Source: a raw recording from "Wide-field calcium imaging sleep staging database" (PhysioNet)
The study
The collection holds widefield GCaMP recordings of 12 mice at 16.81 Hz, divided into 10 s epochs that the authors scored as wake, NREM sleep, REM sleep or artefact. It was made as a database for sleep staging from calcium imaging.

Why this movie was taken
It is one of many recordings in the collection. This minute was picked to include a change of state if there was one, not for what it shows, so it may be uneventful. The authors scored 0-30 s as awake and 30-60 s as NREM sleep. The whole dorsal cortex is imaged live in one grey-scale panel; the front of the brain appears to be up. GCaMP reports calcium; single cells are not resolved. Mid-grey is baseline, white +2.8% and black -2.8%, with one contrast throughout; outside the brain is black. The whole-brain mean appears to have been removed, so shared slow waves are hidden and regions can look opposed. There are 504 frames over 60 s (about 0.12 s apart), each the mean of 2 and enlarged 4-fold. Scale, exact genotype and scoring method are not given. No stimulus is mentioned.

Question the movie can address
Does the pattern of relative calcium signal across the dorsal cortex, in space or time, differ between epochs scored awake and NREM sleep, and if so where and when?

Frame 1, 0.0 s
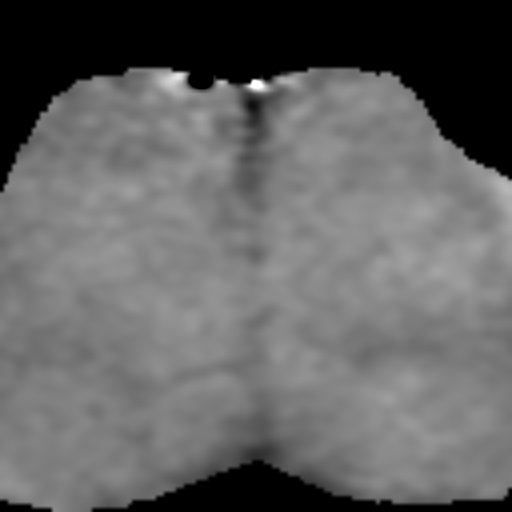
The two hemispheres of the mouse dorsal cortex are seen from above: frontal and motor areas at the front, somatosensory areas at the sides, retrosplenial cortex along the posterior midline and visual areas behind. GCaMP brightens when spikes and synaptic input raise calcium inside the cells, so each patch reports the summed activity of many neurons and their processes, probably mainly excitatory ones. Thalamic input, local recurrent circuits and callosal axons link these areas, often making matching regions of both hemispheres rise together. In waking, neuromodulators such as acetylcholine and noradrenaline keep cortex depolarised and its activity regionally varied; in NREM sleep, as they decline, neurons elsewhere are known to alternate between active and silent periods as slow waves. Here the shared part is apparently subtracted, so only differences between regions can reveal the change.

The mouse is scored awake, and at this instant no cortical area stands out: both hemispheres sit near baseline, with weak, fine mottling and no clear mirrored pattern. The strongest departure is low signal along the frontal midline, with another at the posterior midline. Both lie where large venous sinuses run, so blood or slight movement may explain them as well as reduced neuronal calcium. One frame cannot establish a waking pattern.

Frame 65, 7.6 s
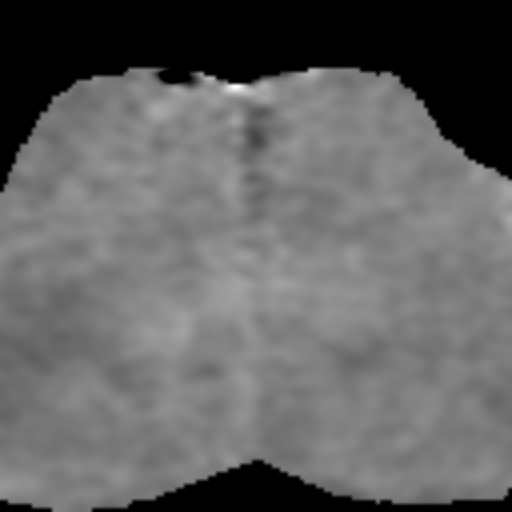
The awake cortex stays only weakly differentiated, but it makes one brief backward shift and later a faint split between medial and lateral areas. From about 1.9 to 2.4 s, frontal cortex on both sides falls up to 0.5% below the mean while parietal and visual cortex sits slightly above it; by 3 s the difference has gone. By 6.3 s, medial parietal cortex and neighbouring somatosensory cortex on both sides sit slightly above baseline while lateral areas, probably whisker somatosensory and auditory cortex, sit below it. By 7.6 s the contrast survives mainly in one hemisphere, so the two sides are only loosely matched. Callosal and shared thalamic input could produce the bilateral phases, and local circuits the later asymmetry. Because the shared signal is apparently removed, low signal may mean only that these neurons were less active than others, not that they fell silent. Slow blood-volume changes could contribute too.

The low signal along the frontal midline nearly vanishes at 2.5 s and is back beyond its starting depth by 4.2 s, while the posterior midline one fades, partly returns and fades again. Such waxing and waning along the sinus fits blood or movement at least as well as neuronal calcium.

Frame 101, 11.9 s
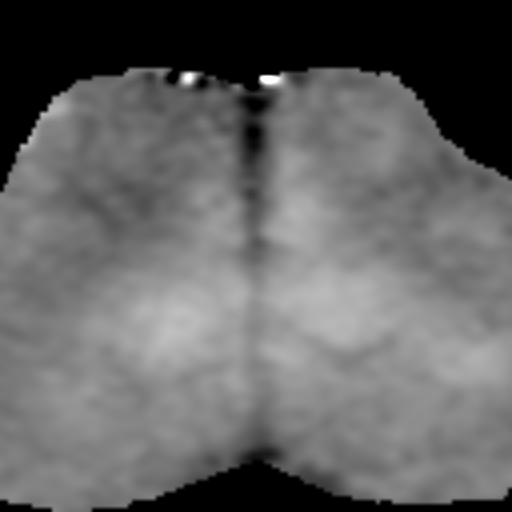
The awake cortex organises into a clearer bilateral pattern: medial parietal cortex and the adjoining somatosensory cortex, probably hindlimb and trunk areas, become more active than lateral and much of frontal cortex. First, at 8.0-8.2 s, frontolateral cortex on both sides rises to about 0.5% while visual cortex dips, so waking neurons can favour the front for a fraction of a second. Parietal cortex on both sides is raised by 9.1 s and stays modestly so, with varying symmetry, then strengthens between 11.2 and 11.9 s to about 1.1%, when medial motor cortex joins, mainly in one hemisphere. Callosal links and shared thalamic drive could recruit matching areas together; a body movement is one possible trigger, but behaviour is not shown. A rise within 0.7 s suits calcium, though blood volume or motion may contribute, since thin vessel-like lines also change in parietal cortex.

The frontal midline sinus darkens sharply in the same step, as does the posterior midline. A sinus contains no GCaMP neurons, so when all cortex brightens, subtracting the mean pushes it below baseline. The surge at 11.9 s may therefore include a hidden cortex-wide rise, during scored wakefulness.

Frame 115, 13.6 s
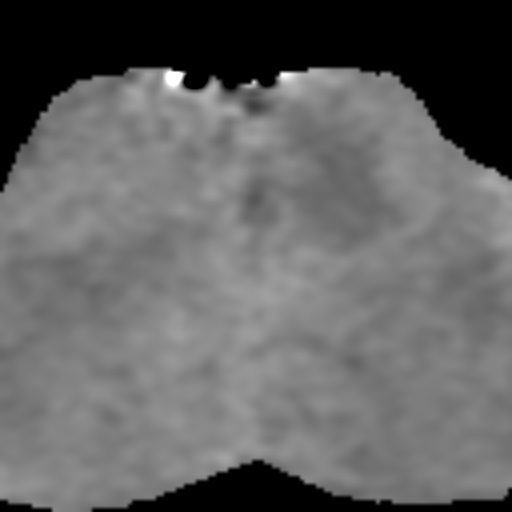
The parietal surge dies away and the awake cortex returns toward near-uniform relative activity. Medial parietal and neighbouring somatosensory cortex fade together on both sides, still raised at 12.5 s and less than half as strong by 13.0 s; by 13.4 s one hemisphere is close to baseline while the other keeps a small excess. Neurons there probably stopped firing above the rest of cortex as the shared drive ended, with the tail stretched by calcium clearance and GCaMP's slow release of calcium. A fall within about 1.5 s suits calcium, although some blood-volume change could follow on this timescale too.

The midline sinus signal recovers sooner, mostly by 12.5 s, although a weaker frontal segment reappears at 12.8 s. If it marks a hidden cortex-wide rise, that rise ended first and the parietal excess outlasted it; movement remains possible.

Frontolateral cortex is mildly low on both sides until about 13.0 s. The hemisphere that was lower at 11.9 s then recovers, while frontal-motor cortex opposite stays low. This suggests locally independent activity, though the difference is small.

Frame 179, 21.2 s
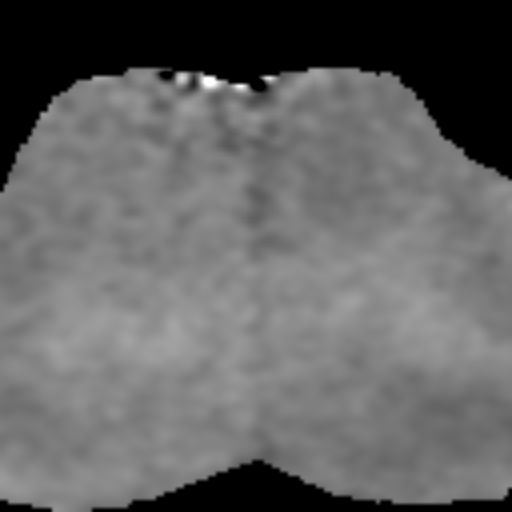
The awake cortex shifts its relative activity sharply backward, then gathers it in parietal and somatosensory cortex. Visual cortex in one hemisphere is mildly raised from 14.9 s and surges at 15.5 s to 0.8%, about twice its counterpart, as frontolateral areas on both sides, probably motor and anterior somatosensory cortex, fall to about -0.5% within roughly 0.1 s. The low front and raised parietal-visual cortex last until about 16.3 s and weaken by 17.4 s. Medial parietal cortex then rises on both sides from about 17.7 s, and by 19.9 s its activity forms a band reaching into posterior somatosensory cortex, with visual cortex lower behind it. The band is fainter at 21.2 s. Shared thalamic and callosal drive probably recruits these areas in bouts.

The sinus darkens from 14.9 s, is darkest at 15.5-15.8 s during the backward shift, and darkens again by 19.8 s; paired vessel-like lines in parietal cortex darken too. Vessels lacking GCaMP would do this during a hidden cortex-wide rise, so shared and regional changes may coincide here, though blood or motion could mimic it. At 19.5 s the midline instead brightens for about 0.1 s as medial motor and hindlimb cortex jumps and a dark fringe appears at one lateral edge, so slight movement probably contributes.

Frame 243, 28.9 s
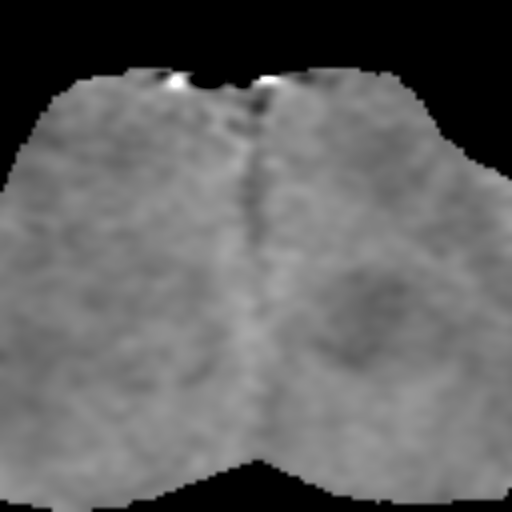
Parietal and adjoining somatosensory cortex passes through two more bouts of raised activity, then one hemisphere's share of it dips briefly below the mean, still within the epoch scored awake. A patch in one hemisphere's somatosensory cortex leads from about 22.1 s. By 23.7 s both sides are raised, that hemisphere more, while anterolateral cortex is low. The sinus and the parietal vessel lines darken sharply in the same frame, so the possible hidden cortex-wide rise again coincides with regional contrast.

The bout is gone by 25.0 s. Lateral cortex, probably whisker somatosensory or auditory, is low on both sides at 25.5-26.0 s and stays lower in one hemisphere until about 27 s. Medial parietal cortex meanwhile rises again from 26.0 s, mostly stronger in the hemisphere that did not lead before, and the pattern weakens by 28 s. At 28.9 s parietal-somatosensory cortex in the earlier leading hemisphere is low, with only a faint counterpart opposite, while medial motor cortex on both sides and retrosplenial cortex are slightly raised. The patch is clear for only about 0.1 s. Local loss of firing, as in drowsy animals elsewhere, could cause this, but so could ordinary waking variation or noise.

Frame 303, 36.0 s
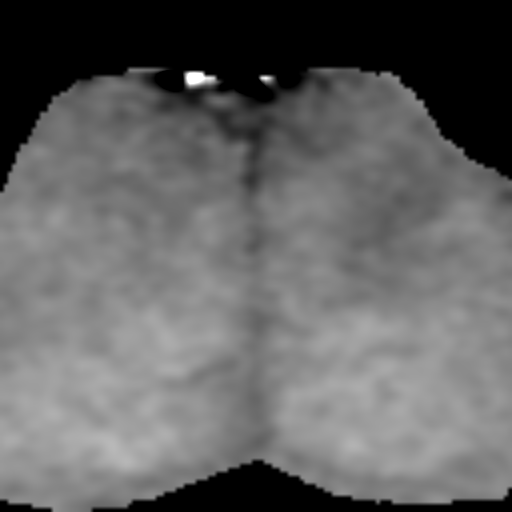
The cortex crosses into the epoch scored NREM without an abrupt switch; over several seconds its strongest relative activity moves to visual cortex and then spreads forward. In the last second scored awake, frontolateral cortex is already low on both sides and the sinus dark. The somatosensory patch that was low at 28.9 s is back above the mean by 29.3 s; both sides dip at 30.0-30.1 s, and from 30.6 to 31.7 s this cortex stays low, more in one hemisphere. Such repeated dips argue against one lasting local silence. The midline is raised at 31-32 s, as a hidden cortex-wide fall would produce, though blood or motion could too.

After a nearly uniform phase, visual cortex rises from 34.7 s, leading in one hemisphere and reaching 0.6-0.9% by 35.2 s, while lateral somatosensory cortex is low and the sinus darkens. Parietal and hindlimb somatosensory cortex follow by 35.5 s and lateral somatosensory cortex by 35.7 s. Visual cortex rises again by 36.0 s, with frontal cortex low. This order resembles the visual-to-motor slow waves seen by voltage imaging in sedated mice (PMC5401891), but mean removal leaves travel unproven. A backward shift also occurred at 15.5 s, so posterior excess is not specific to sleep.

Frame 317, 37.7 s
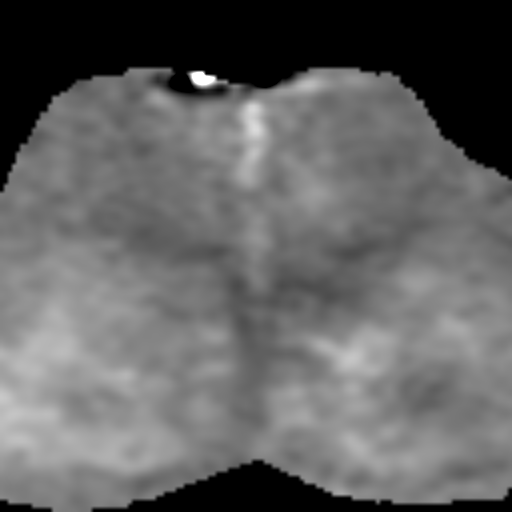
The cortex, now scored NREM, passes from a posterior surge toward what may be a shared trough, with different regions at different phases. Visual cortex surges on both sides at 36.6 s, to 1.0-1.4%, and again near 37.3 s, while frontal and motor cortex, low since about 36 s, sinks to about -0.8%. The sinus is dark until 36.6 s, hovers near baseline until about 37.3 s and turns clearly bright from 37.4 s, as a hidden cortex-wide rise giving way to a fall would produce. This reversal takes about a second in all, so blood volume as well as movement could contribute.

The relative low spreads backward: hindlimb somatosensory cortex joins it by 37.0 s and medial parietal cortex slips below the mean by 37.5 s. By then the frontal areas are partly recovering, so the low zone narrows to a band along a sharp border with raised lateral somatosensory and visual cortex, while posterior activity breaks into patches. Frontal neurons may have quieted first and begun recovering first. Front-to-back slow waves are known from other work, but one episode with the mean removed cannot separate travel from staggered local recovery.

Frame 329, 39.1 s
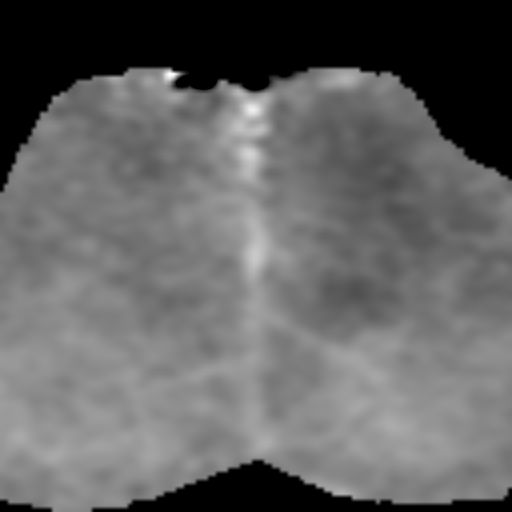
The cortex, scored NREM, stays in the trough of the possible hidden wave while local areas change on their own schedule. The frontal sinus remains bright and the signal spreads back along the midline. From 38.4 s the parietal vessel lines also turn bright, the reverse of their darkening in waking bouts, as a sustained fall in calcium across cortex would produce. This has now lasted over 1.5 s, longer than a typical single silent period, so several slow-wave cycles, a slower drop in activity, blood volume or movement could contribute. Low-frequency swings in cortical blood volume are known to grow in mouse NREM sleep (PMC7758068).

The frontal recovery proves partial and mostly one-sided. Motor cortex in one hemisphere holds a modest excess from 38.0 to 38.6 s, interrupted for a moment, then loses it by 38.8 s and is low by 39.1 s. Behind it, medial, probably hindlimb, somatosensory cortex starts near -0.6% on both sides and climbs back toward the mean, while the neighbouring, probably forelimb, area in the same hemisphere as the motor excess falls to about -0.6%. Neighbouring circuits therefore move in opposite directions within a second, which argues against a simple silence sweeping backward. The posterior patches meanwhile merge into a more even, mildly raised visual-parietal zone.

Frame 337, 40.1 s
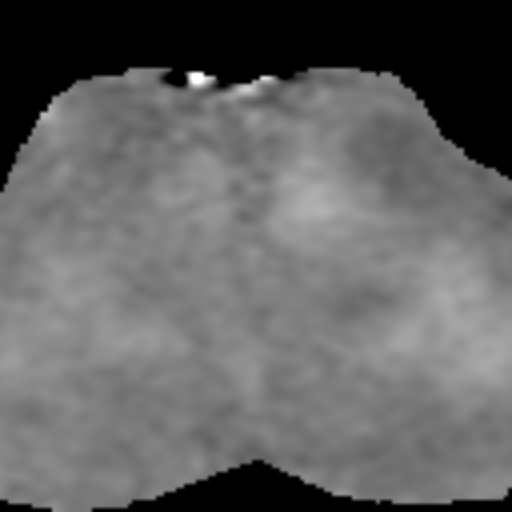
The cortex, scored NREM, leaves the trough of the possible hidden wave as relative activity moves out of visual cortex. The sinus and parietal vessel lines weaken at 39.2 s, brighten again at 39.5 s and lose nearly all their excess by 40.1 s, as an uneven cortex-wide recovery of calcium would produce. Blood or movement, including undersampled heartbeat, could add such flicker.

Medial motor cortex begins rising within about 0.1 s, and on both sides: each hemisphere reaches about 0.6% at 39.5 s and stays raised to 39.8 s. Both sink to near the mean just before 40.0 s and return by 40.1 s, now more strongly in the hemisphere that was low at 39.1 s. Its neurons are probably re-engaging in short bouts, shared through callosal or thalamic links at first and less evenly afterwards. Lateral somatosensory cortex, already raised in one hemisphere, rises in the other from 39.5 s, while visual cortex drops to or below the mean. Because shared signal is apparently removed, visual cortex may merely have been overtaken. This staggering resembles local NREM slow waves elsewhere, but it does not prove sleep.

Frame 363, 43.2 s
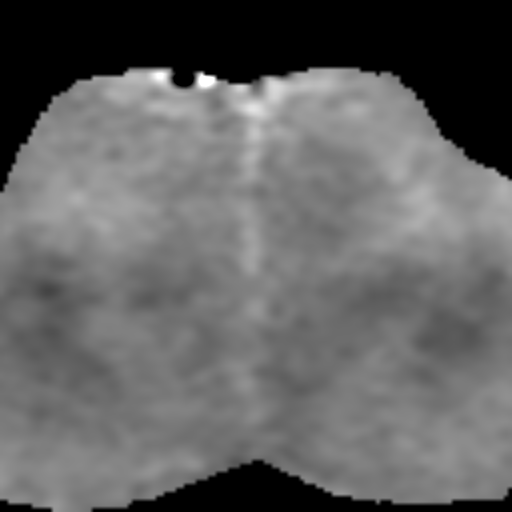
The cortex, scored NREM, probably runs through another rise and fall, with frontal areas leading both. At 40.4-40.6 s frontolateral motor cortex surges for about 0.2-0.3 s, to 0.9% in one hemisphere and 0.6% in the other, and the frontal sinus darkens moderately, as in a hidden cortex-wide rise. The earlier motor bouts may have been this surge's onset. Within half a second the excess has moved to somatosensory and parietal cortex on both sides, about 0.65% by 41.0 s, and frontal cortex is low.

The sinus then turns bright by 41.6 s, peaks near 42.2 s and has weakened by 43.2 s, suggesting a shared fall. Relative activity leaves parietal cortex by 42.6 s; by 43.2 s lateral somatosensory cortex is low bilaterally while frontolateral cortex recovers, first in the hemisphere with the weaker surge. Neurons may be falling silent, then recovering, from front to back, so this episode fits a backward-moving slow wave better than the last. Mean removal and possible blood or motion signals leave that unproven, and a bright phase of about 2 s is long for one silent period. Such strong, prolonged sinus brightening did not occur in the waking half of this recording.

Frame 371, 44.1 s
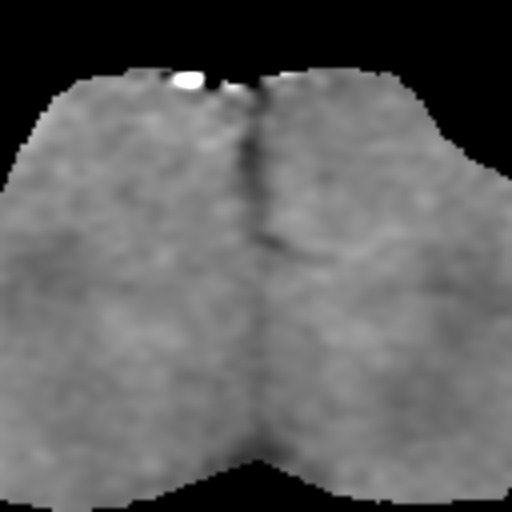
The cortex, scored NREM, probably climbs out of the shared trough into another shared rise, with areas joining roughly from front to back. At 43.2 s frontolateral cortex leads while lateral somatosensory cortex is low on both sides. Medial motor cortex, near the mean until 43.3 s, is raised on both sides from 43.5 s and strongest at 43.6-43.8 s, more in one hemisphere; medial, probably hindlimb, somatosensory cortex rises with it from 43.4 s rather than after it. Parietal cortex on both sides joins by 43.9 s, and by 44.1 s most areas are nearly equal. Backward recruitment from frontal to parietal cortex is therefore plausible, though near-simultaneous motor and somatosensory onset and the lag of lateral cortex throughout also fit staggered local recovery.

The sinus loses its brightness by 43.7 s, then darkens progressively to 44.1 s, joined by the posterior midline. Weak regional contrast with a very dark sinus is what near-synchronous firing across cortex would leave after mean removal. A tributary vein darkens in only one hemisphere, however, so blood or slight movement probably contributes.

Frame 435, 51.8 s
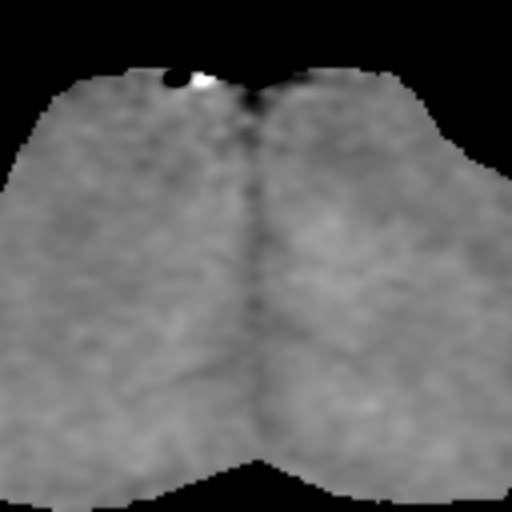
The cortex, scored NREM, keeps redistributing its activity between front and back, mostly in matching areas of both hemispheres. Motor and anterior somatosensory cortex builds from 45.0 s to 0.8-0.9% on both sides near 45.6 s, while retrosplenial and visual cortex is low. Within about 0.2 s this excess collapses and paired somatosensory-parietal patches dominate, lasting to about 46.8 s, with a brief one-sided visual rise at 46.2 s. The front may have quieted first, or one volley may have passed backward.

After a nearly even phase at 47.5-48.1 s, a second, somatosensory band builds on both sides, peaks at 49.3 s and persists to about 50.8 s, without frontolateral cortex. Visual cortex then rises on both sides at 51.2 s for about 0.3 s as the band fades, and medial somatosensory cortex returns by 51.6 s. Here activity jumps rather than travels, so these are probably separate recruitments through callosal and thalamic links. The paired patches also resemble waking bouts, so they do not mark sleep.

The sinus darkens through most of this interval and nearly vanishes around 48 s, consistent with repeated shared rises, though blood or motion could add. It never brightens strongly, so sustained brightening is intermittent even within NREM.

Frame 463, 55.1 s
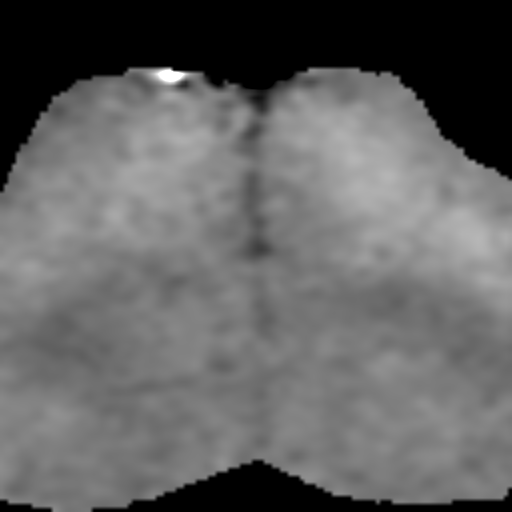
The cortex, scored NREM, swings from posterior to frontal activity, probably as frontal neurons lead another shared rise. The parietal excess has evened out by 52.4 s, and frontolateral cortex rises unevenly on both sides, to 0.2-0.5% at 52.6 s with a dark sinus and again near 53.1 s without one, so a shared drive and more local firing may alternate. By 53.5-54.0 s medial frontal cortex is low on both sides while medial parietal and retrosplenial cortex is modestly raised.

Frontolateral activity returns on both sides at 54.5 s, and by 55.1 s motor and anterior somatosensory cortex is strongly raised, to 0.65% in one hemisphere and 0.86% in the other. Visual cortex of the stronger hemisphere is also raised at 54.7-55.0 s and falls as the frontal excess peaks. A low band, probably whisker somatosensory cortex, lies behind a sharp border, and the frontal sinus is dark again. These neurons may have joined late or simply fired less. The midline did not brighten in front around 54.0 s, so there is little sign of a preceding shared fall.

A bilateral frontal excess also appeared briefly in waking, at 8.1 s; here it is stronger and lasts about a second. Blood or motion may contribute.

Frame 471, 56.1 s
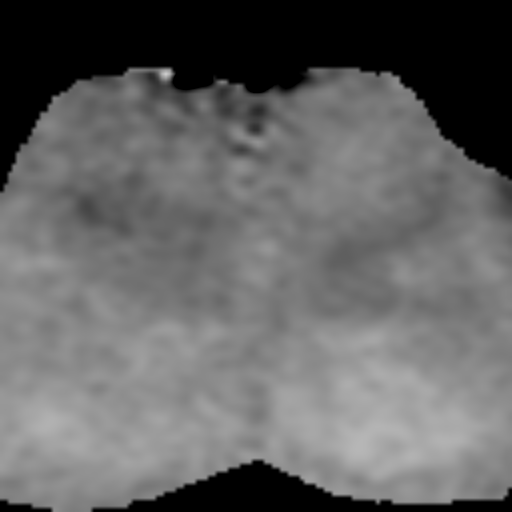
The cortex, scored NREM, hands its relative activity from frontal to visual areas, with the final switch taking only about 0.2 s, probably as one shared rise ends. Visual cortex rises to 0.5% at 55.5 s in the hemisphere with the stronger frontal activity, while its counterpart stays near the mean, motor cortex is still raised and somatosensory cortex between them stays low. This looks like separate posterior recruitment, perhaps thalamic or corticocortical, rather than a continuous wave passing backward. The visual excess nearly fades at 55.7 s as motor cortex peaks in that same hemisphere, then returns strongly by 55.9 s on both sides, when the frontal excess collapses.

By 56.1 s, posterior motor and medial somatosensory cortex is low on both sides. Frontal neurons probably quieted first, but a switch this fast may be exaggerated by mean removal, with visual cortex overtaking them. The sinus, dark along its length at 55.5 s, is less distinct by 56.1 s though still below baseline, as a fading hidden rise would produce; flicker at the frontal midline also suggests movement or blood.

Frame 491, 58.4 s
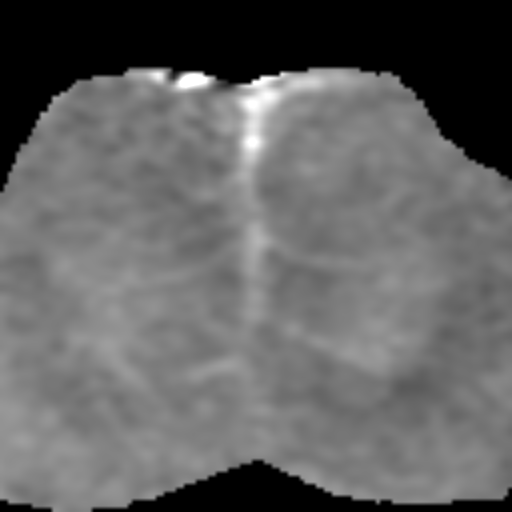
The cortex, scored NREM, sinks into another apparent shared trough, with frontal areas dropping first and posterior areas following. As visual cortex loses most of its excess, somatosensory-parietal cortex stands out in matching patches on both sides by 56.9 s. Motor cortex is low bilaterally by 57.3 s in front of a sharp border, as at 37.4 s. The medial patches fall to near the mean and activity is strongest laterally at 57.5 s, mainly in one hemisphere, before that fades too; only faint patches remain at 58.4 s. Their neurons probably kept firing after frontal ones had quieted, then became much less active.

The sinus rises above baseline from about 56.6 s and is strongest at 58.1-58.4 s, joined by parietal veins on both sides, just as regional contrast falls by about half. Widespread quiet would leave this after mean removal: the counterpart of the dark sinus and even cortex at 44.1 s. However, a build-up over about 1.5 s, following a strong frontal rise, also suits delayed blood-volume change. Visual excess giving way to somatosensory excess also argues against a simple front-to-back wave.

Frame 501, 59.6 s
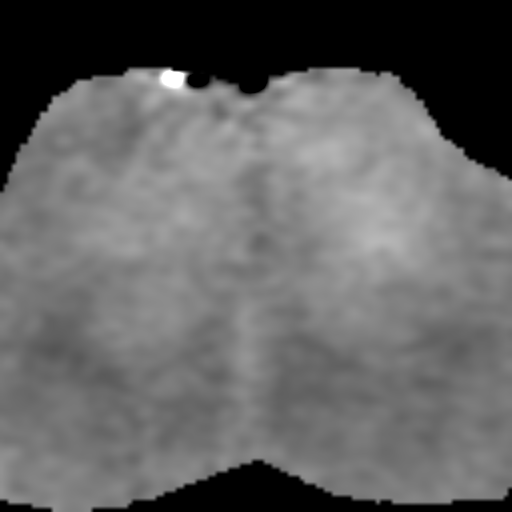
The cortex, scored NREM, probably climbs out of the shared trough, with activity now recruited forward rather than backward. Somatosensory patches are clearer again on both sides by 58.7 s. The medial patches stay modestly raised at 59.0 s while lateral cortex falls below the mean. A curved band near the motor-somatosensory border then rises by 59.4 s, mainly in one hemisphere, and by 59.6 s motor and anterior somatosensory cortex is raised on both sides, with visual cortex low. Local corticocortical spread could do this, as could staggered recovery.

The sinus peaks around 58.7 s and fades unevenly. At 59.6 s its frontal part is slightly dark relative to neighbouring cortex while its posterior part stays faintly bright. A single subtracted mean cannot explain that split, so scattered light from neighbouring cortex, blood or movement must contribute.

Within this minute, frontal-posterior swings and sustained sinus brightening are clearer in the NREM half, but one uneven minute cannot make them sleep markers.

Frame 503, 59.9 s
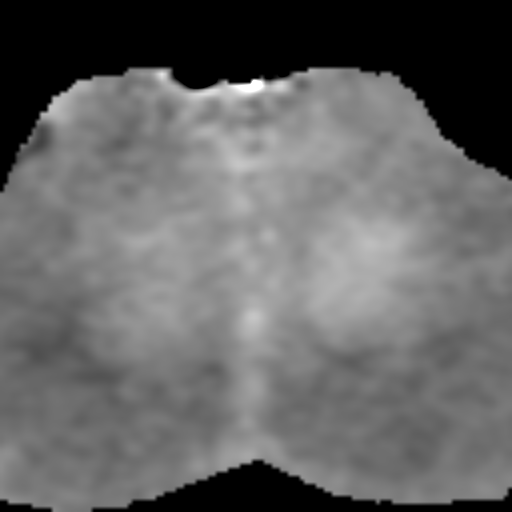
The cortex, scored NREM, does not sustain the frontal rise: its relative activity slips back from frontolateral motor into medial motor and somatosensory cortex. Frontolateral motor cortex, near 0.8% in the stronger hemisphere just after 59.6 s, halves by 59.9 s, while a broad somatosensory patch, probably forelimb and hindlimb areas reaching toward parietal cortex, consolidates in that hemisphere. A fainter counterpart lies opposite, medial motor cortex stays raised on both sides, and visual cortex stays low. Frontolateral neurons probably fired only briefly before quieting, while local recurrent circuits sustained somatosensory firing. Forward recruitment is thus at most a short episode.

The sinus turns bright again along its length, its frontal part jumping by nearly 1% in about 0.1 s and then halving. A renewed shared fall could do this, but the jump is abrupt, it brightens in separate spots, and bright and dark fringes flicker at the frontal edge and at one lateral edge. The same combination of midline flash, medial surge and lateral fringe occurred awake at 19.5 s, so slight movement probably contributes. The recording ends before a full recovery can be seen.

